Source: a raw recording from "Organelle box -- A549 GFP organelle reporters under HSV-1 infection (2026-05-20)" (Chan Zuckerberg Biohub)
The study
Live human lung adenocarcinoma cells (A549), each well carrying one of eight GFP-tagged organelle markers, were left uninfected or given mCherry-tagged herpes simplex virus 1 (HSV-1) at MOI 3 and imaged on a spinning-disk confocal every 3 h.

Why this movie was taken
It is one field of many, collected to record organelles and cell shape over time with and without virus; it was not chosen for what it shows. This is infected well C3 (16 fields); well D3 (9 fields) is the uninfected control with the same marker. Four panels of the same field: top left, COG8-GFP (Golgi apparatus marker), maximum projection that may miss part of the cells' depth; top right, label-free phase, one plane; bottom left, the virus's mCherry, which fills infected cells, one plane; bottom right, Hoechst (DNA), one plane. Eight frames at 0, 3, 6, 9, 12, 15, 18 and 21 h after virus was added; 0.349 µm per pixel. Contrast is fixed, gamma 0.7, and bright parts can saturate. Bleaching, drift and focus are uncorrected. Cells may move, divide or detach unseen between frames. Fields of a well may overlap and are not independent replicates.

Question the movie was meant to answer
Do the COG8-GFP signal, cell shape, nuclei and viral mCherry change over 21 h after virus is added, and if so, when and in which cells?

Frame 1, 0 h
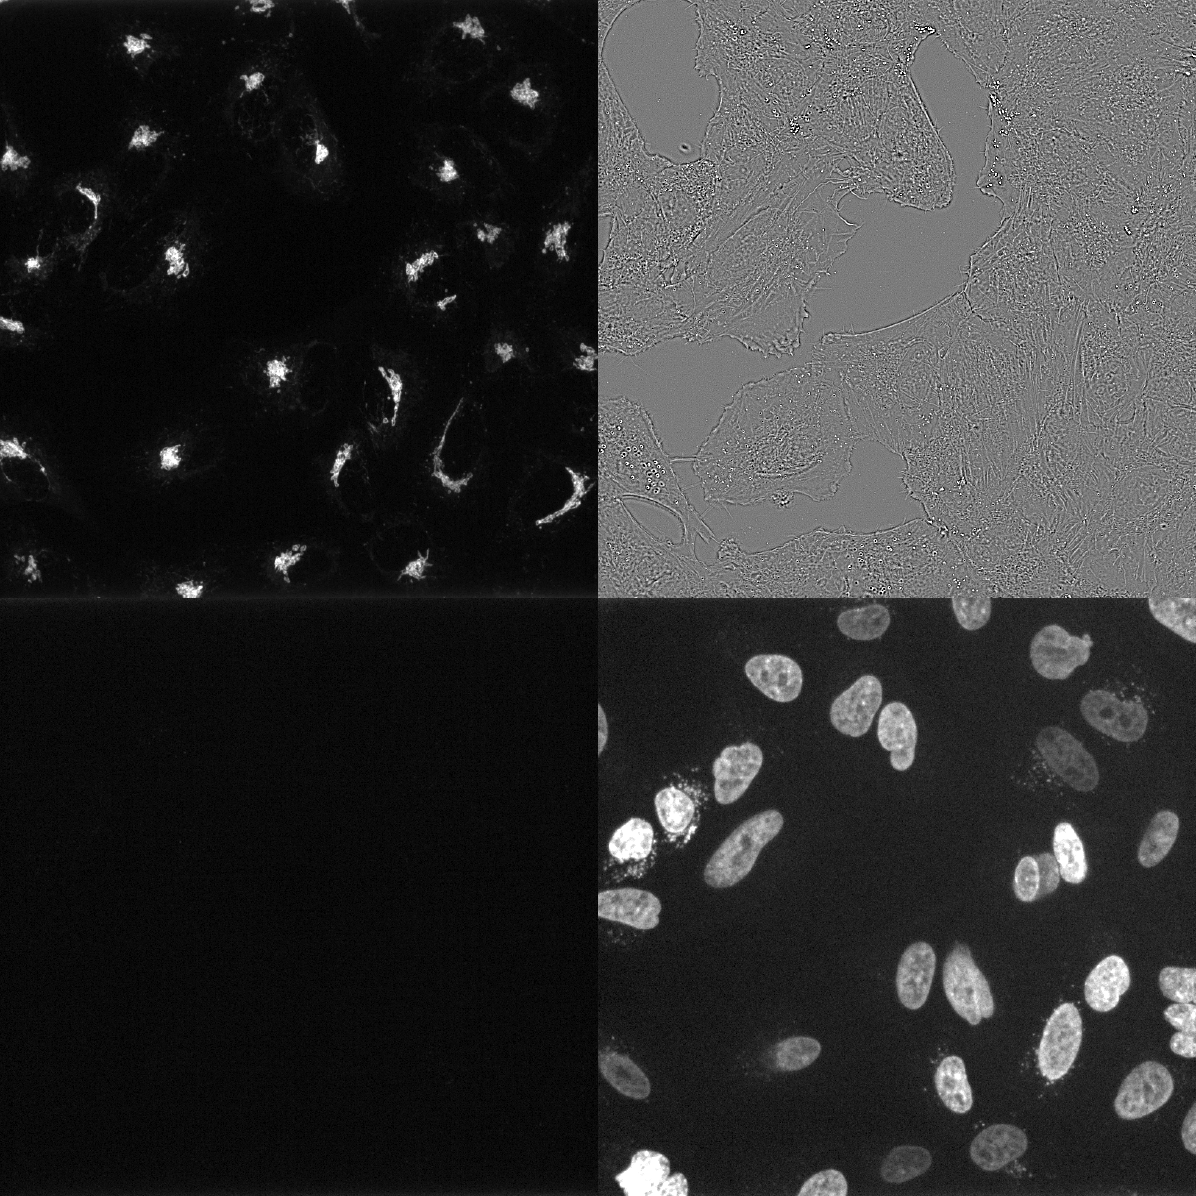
These A549 lung epithelial cells are still running an ordinary secretory pathway, with no sign yet of viral gene expression. COG8 is a subunit of the COG complex, which tethers vesicles recycling within the Golgi and so keeps glycosylation enzymes in their proper cisternae. Dynein and microtubules normally gather the stacks beside the nucleus, and here COG8-GFP marks one compact cluster or curved ribbon against most nuclei, with only faint signal elsewhere in the cytoplasm.

The cells are flat and well spread, joined in a nearly continuous sheet with open gaps bordered by thin lamellar edges. Most nuclei are smooth ovals with textured chromatin and dark nucleolar areas; a few are lobed or unusually bright. Hoechst specks around some nuclei are probably dye held in vesicles, though cytoplasmic DNA cannot be excluded.

The mCherry channel is essentially dark, as expected at the start: HSV-1 must first deliver its genome to the nucleus and express the reporter, so darkness cannot tell us which cells virus has entered. In other work, HSV-1 remodels host chromatin, acquires its final envelope at trans-Golgi or endosomal membranes, and often disperses the Golgi. The series tests whether, and in which cells, such changes accompany mCherry.

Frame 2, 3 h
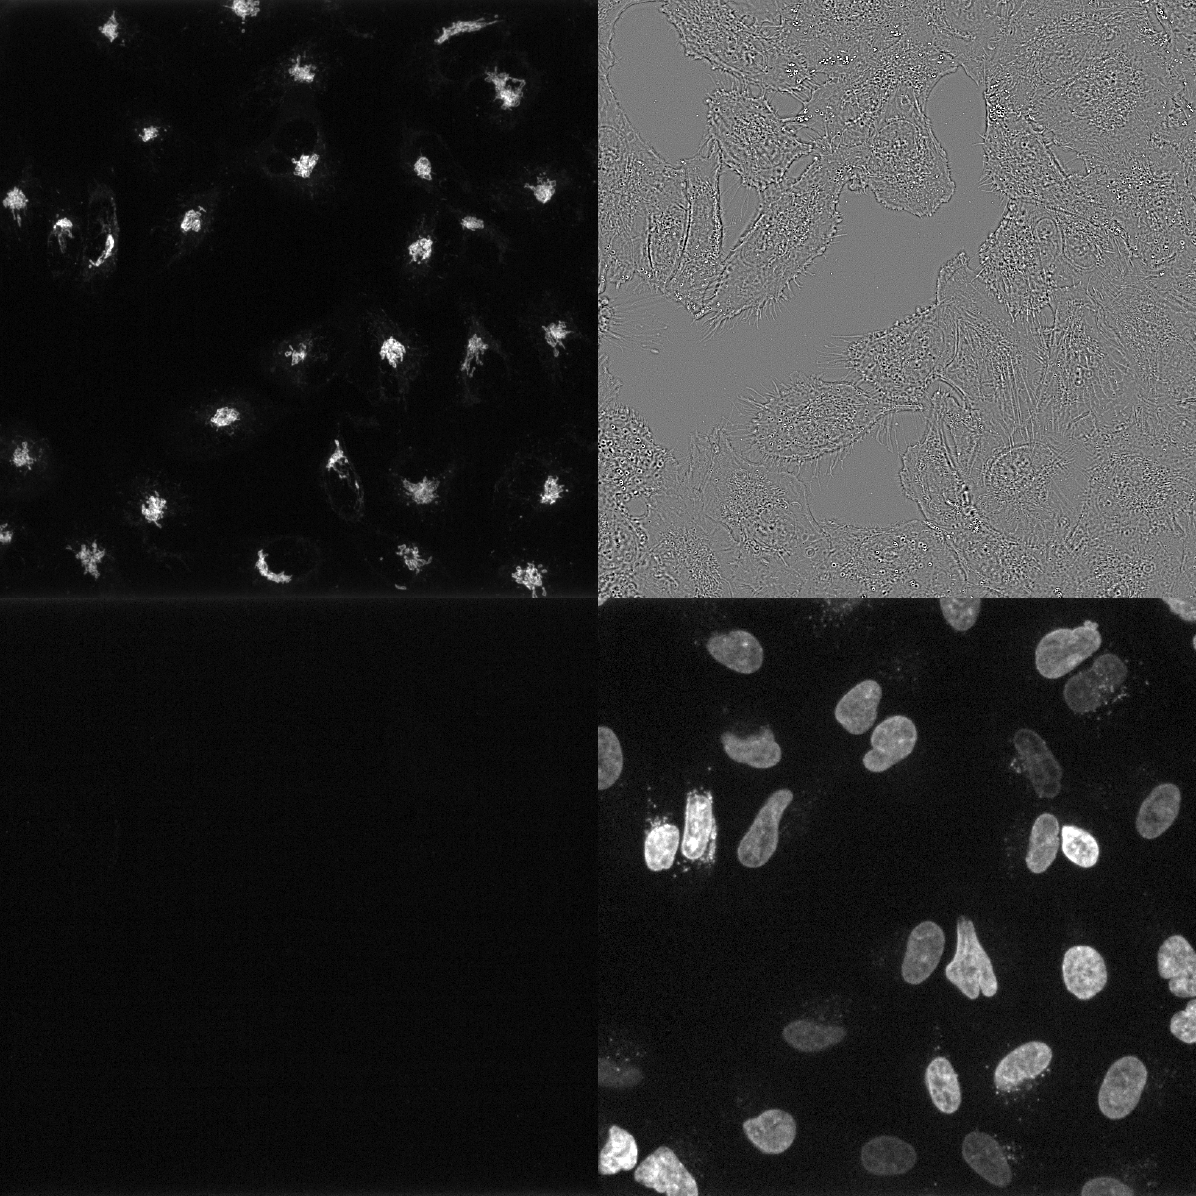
The cells bordering the gaps have pulled in their flat lamellae while the Golgi stays assembled. Fine, straight fibres now fringe several free edges and cross newly bared substrate, as retraction fibres do where adhesions hold while the cell body withdraws. Stronger granular phase contrast fits cells becoming thicker, though focus could contribute. Uninfected cells go the other way over the same interval, keeping smooth lamellae and spreading into their gaps, so ordinary motility is an unlikely cause. Actomyosin contraction or loosened adhesion probably drives the retraction; an early HSV-1 effect and a response to the inoculum both remain possible.

COG8-GFP still forms a compact juxtanuclear cluster in most cells. Fewer long ribbons remain and some clusters look ragged, but cells have moved and there is no clear dispersal.

Several nuclei are indented or reshaped, with smoother chromatin and less distinct nucleolar areas. Early viral chromatin remodelling could do this, but so could a different focal plane or weaker Hoechst. The mCherry channel remains dark, so infection cannot yet be assigned to any cell.

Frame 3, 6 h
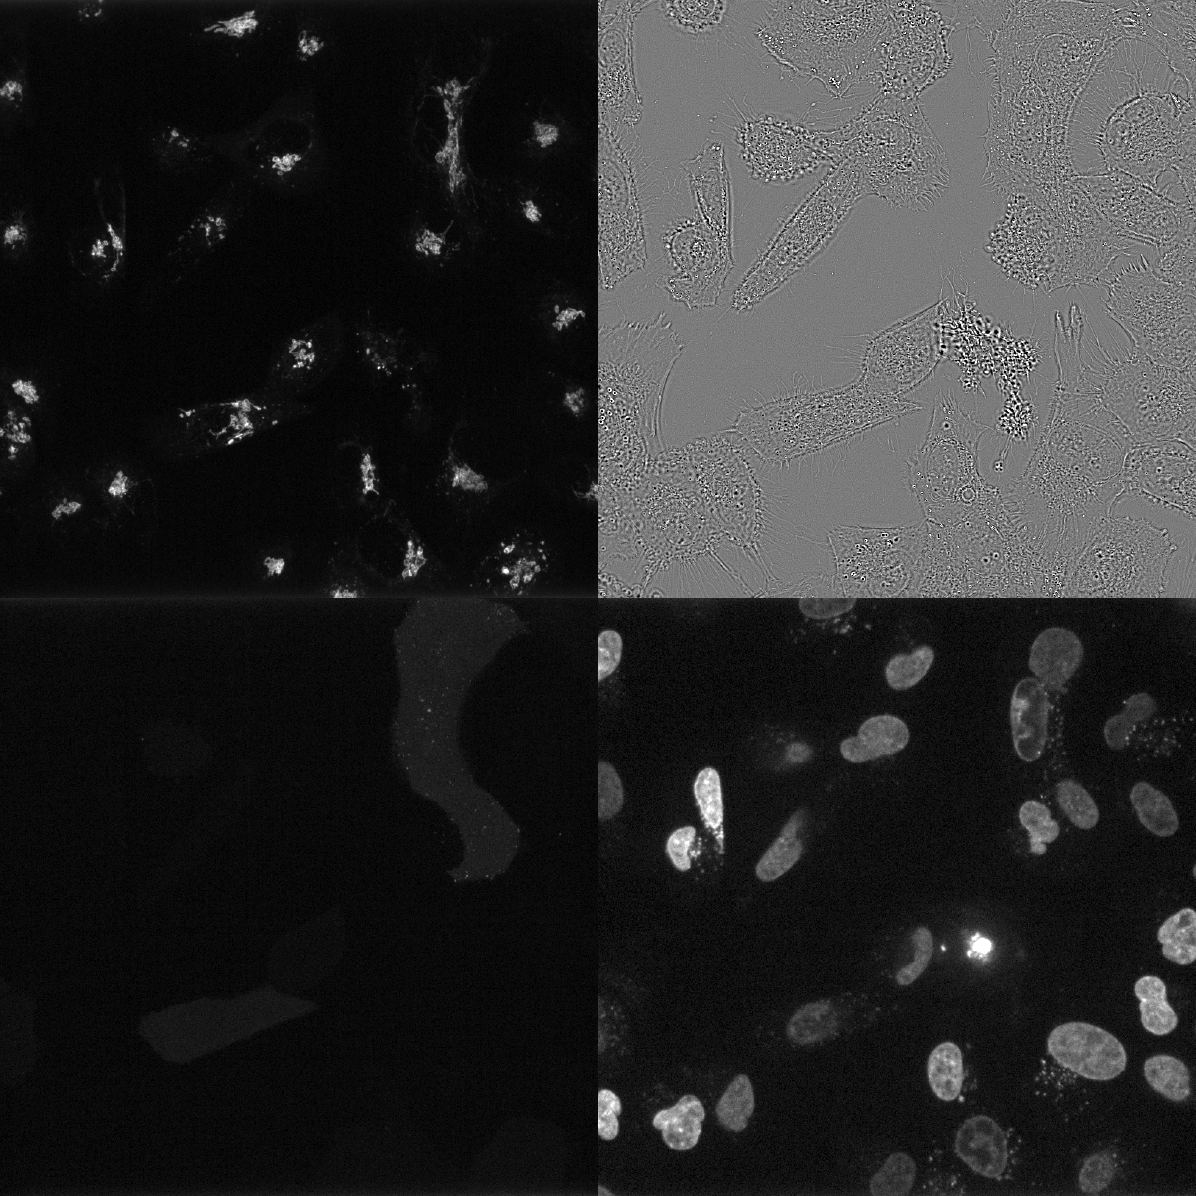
Viral gene expression is now detectable, in only some cells. Diffuse mCherry is strongest in a long domain on the free edge of the sheet, dimmer in a spindle cell by the gap and barely above background in a few others. The long domain is probably already a syncytium: its three nuclei each had their own COG8-GFP cluster at 3 h, but now lie in evenly bright cytoplasm with one Golgi network stretched between them. The fusion itself fell between frames. One nucleus there has chromatin pushed into a rim and patches, as HSV-1 replication compartments do in other work.

The Golgi is losing its compact form in several cells, and total COG8-GFP has dropped by about a third since 0 h while uninfected cells keep theirs. COG8-GFP breaks into scattered spots in the dim spindle cell and some very faint ones, yet stays tubular in the brightest domain, so its dispersal does not simply track mCherry; merging of three Golgi may explain that elongated network.

Cell retraction has gone further, widening gaps that are closing in the uninfected well and leaving more retraction fibres. One cell beside the gap has collapsed into blebs with intensely condensed DNA, resembling apoptosis; without visible mCherry, its death cannot be assigned to infection.

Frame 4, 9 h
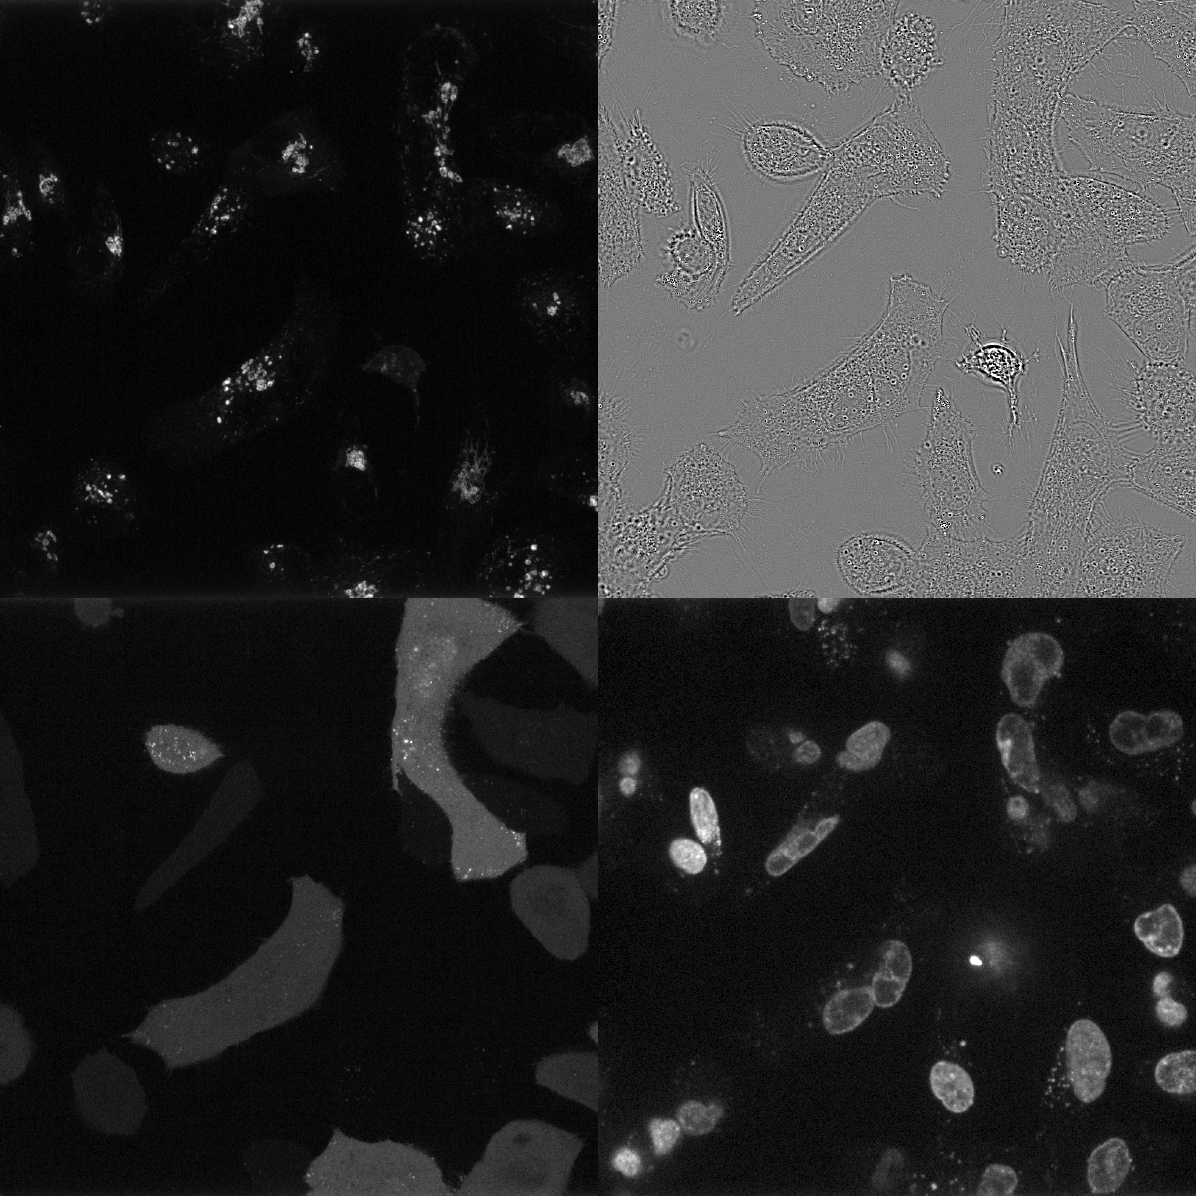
Viral gene expression has spread to most cells and strengthened in those already positive, probably as more genomes become active, though secondary infection could begin to add. A second likely fusion appears beside the central gap: the mCherry-positive spindle cell and its barely positive neighbour share one outline and even mCherry, their nuclei touch, and their Golgi clusters have merged. Viral glycoproteins such as gB, made during infection, can drive such fusion.

Several positive cells' nuclei now have chromatin pressed into thin rims and partitions around dark chambers, as expanding replication compartments do in other work.

The brightest domain's tubular Golgi has broken into rounded spots, and most positive cells show scattered COG8-GFP, while several mCherry-dark cells keep compact or networked Golgi. Dispersal therefore now follows mCherry better than at 6 h, probably because the tubular network was an earlier stage. Total COG8-GFP is down to about half its starting level.

One cell, barely positive at 6 h, is now over twenty times brighter and has contracted to a smooth oval with mCherry puncta. Another, beside the broad upper cell, is rounding while still mCherry-dark. The dying cell has shrunk to a remnant, still without mCherry.

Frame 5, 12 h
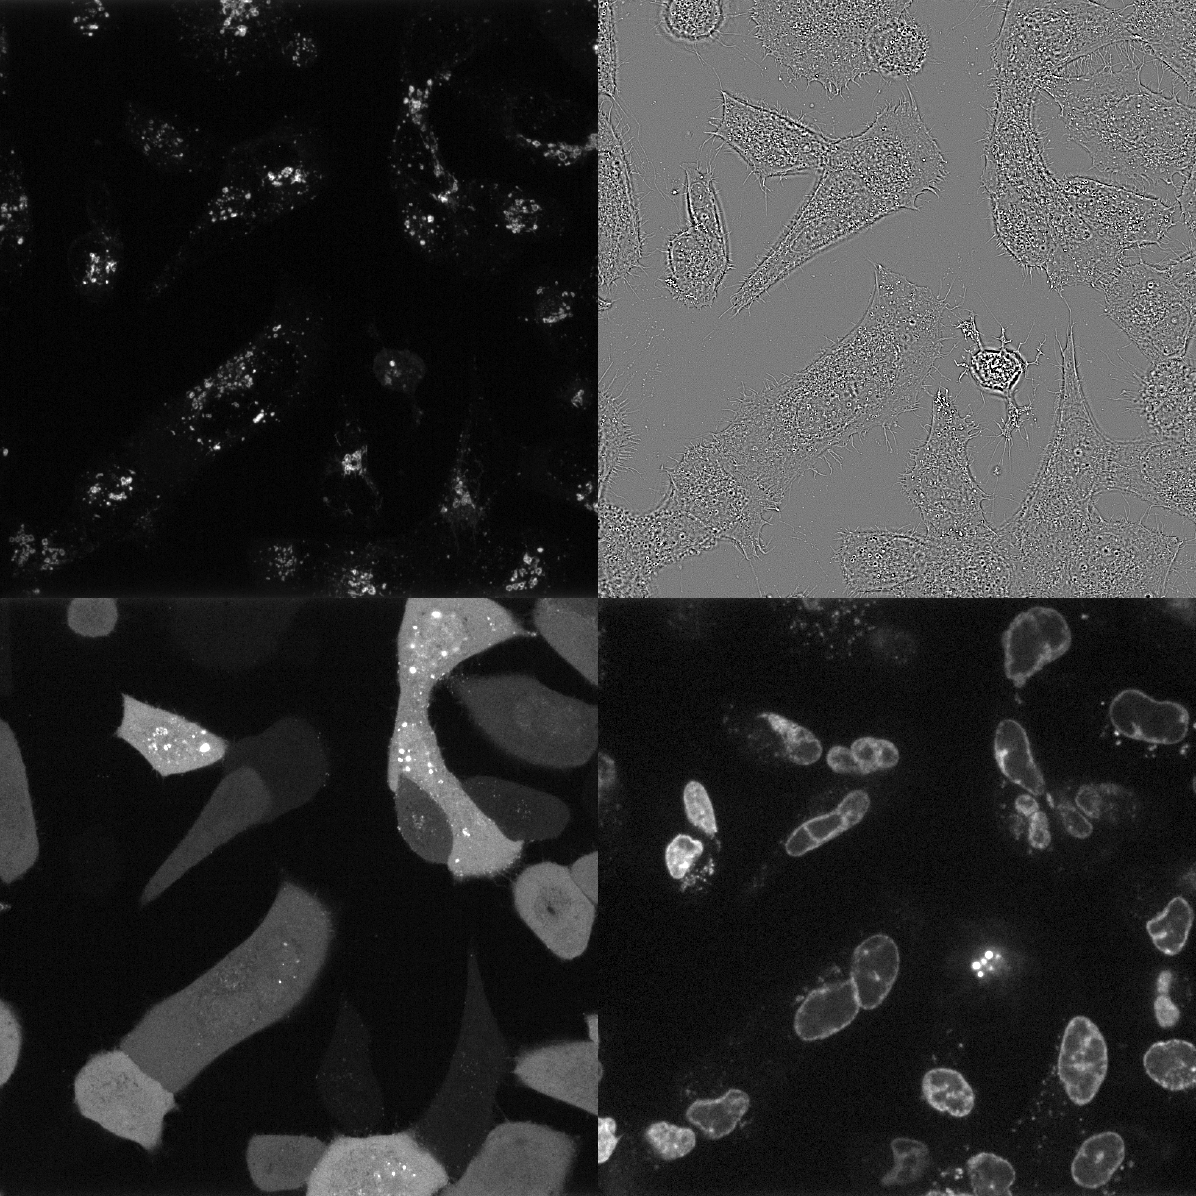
Viral gene expression now reaches most cells, at levels that differ more than twentyfold, and nuclear takeover does not wait for strong mCherry. The two cells below the gap that were dark at 9 h are only dimly positive, yet their chromatin is already pushed into rims and patches, so the reporter probably lags replication there. Older infected nuclei are mostly hollow shells of marginated chromatin. The slender member of the isolated left pair and the rounded cell beside the broad upper cell remain dark, while the pair's rounded member is barely above background as its chromatin begins to hollow.

The Golgi breaks down further as mCherry rises: one newly positive cell's tubular network has shrunk and dimmed, and elsewhere COG8-GFP marks small spots and rings, perhaps swollen cisternal remnants. mCherry puncta have enlarged in the brightest cells; lysosomal accumulation or viral assembly sites are both possible.

The two-nucleus central domain still shares even mCherry, supporting fusion, but sharp steps between other touching cells show fusion is not general. One such step suggests that small nuclei beside the brightest domain belong to a dimmer neighbour.

The contracted oval cell has respread, so its rounding was reversible. The dying cell's DNA has split into several dense globules, strengthening the case for apoptosis, still without mCherry.

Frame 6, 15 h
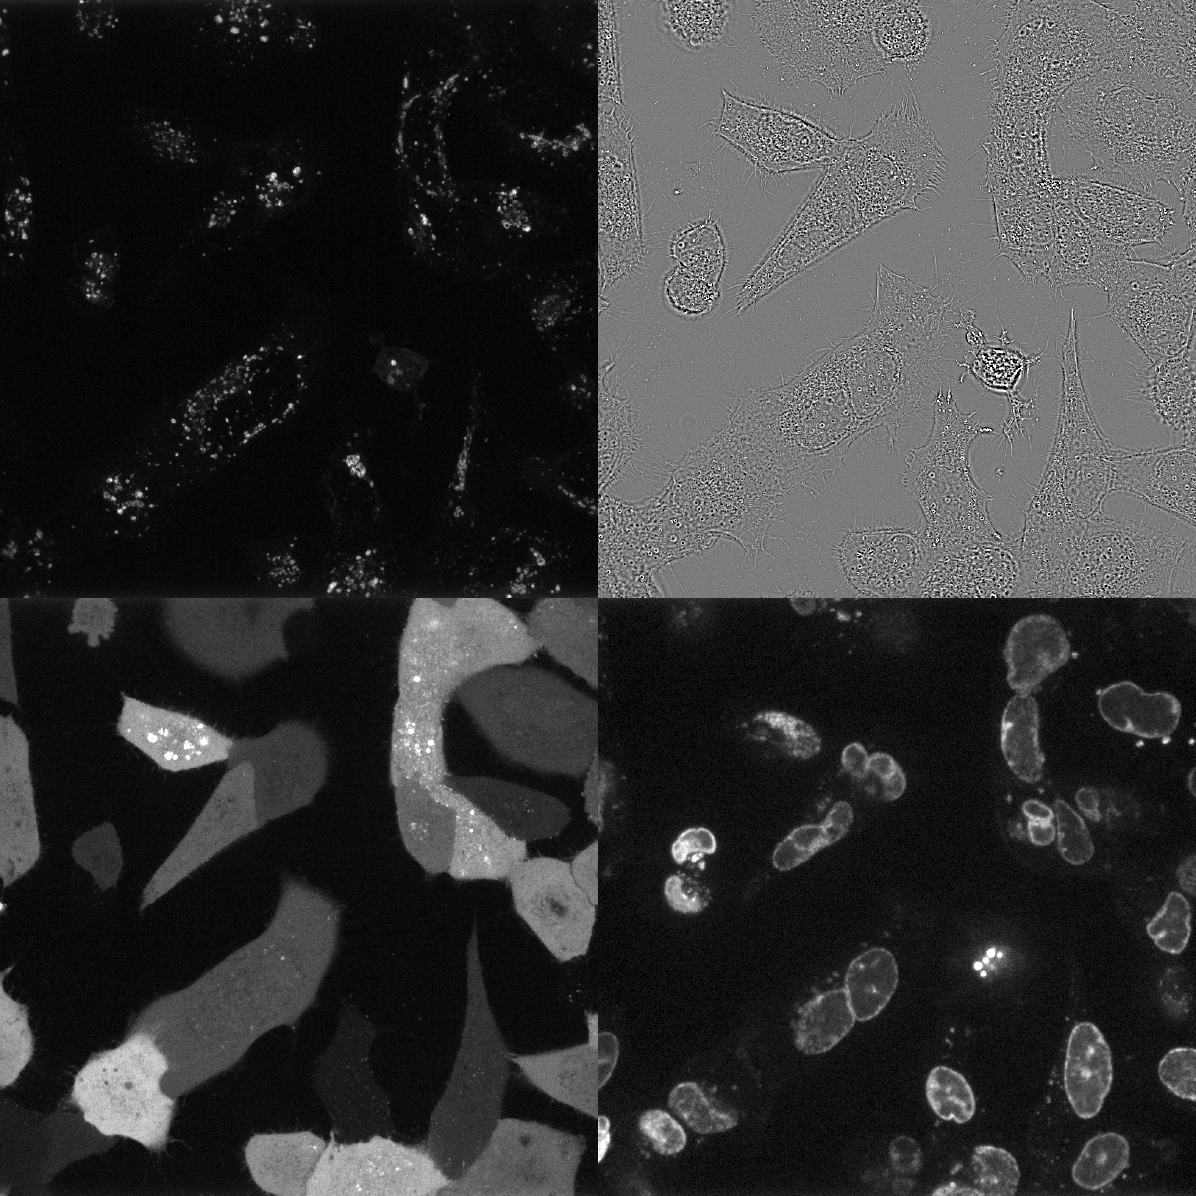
More of the late cells are now turning on viral genes, while established infections continue. The broad upper cell, barely positive at 12 h, is about five times brighter, but the rounded cell at its edge is still almost dark. In the isolated left pair, the two cells have rearranged. The clearly positive upper cell has the half-hollow nucleus that belonged to the rounded, barely positive member at 12 h; the slender member has probably drawn in its long process and nucleus and rounded up below it, still dark. Such late starts could reflect slow primary infection or virus released by neighbours; 3 h sampling cannot separate them.

Golgi remnants are being redistributed. In the brightest domain, COG8-GFP spots now line both sides of its nuclei, and in the two-nucleus domain finer spots ring the nuclei. The slender cell below the gap has its network drawn into a streak along its long axis. Fragments may align on microtubules or be displaced by crowded cytoplasm. A dim neighbour with marginated chromatin keeps a compact cluster, so nuclear remodelling can precede Golgi dispersal.

Large mCherry bodies grow in the small angular cell, but the brightest domain becomes more finely granular. Persistent mCherry steps still argue against widespread fusion.

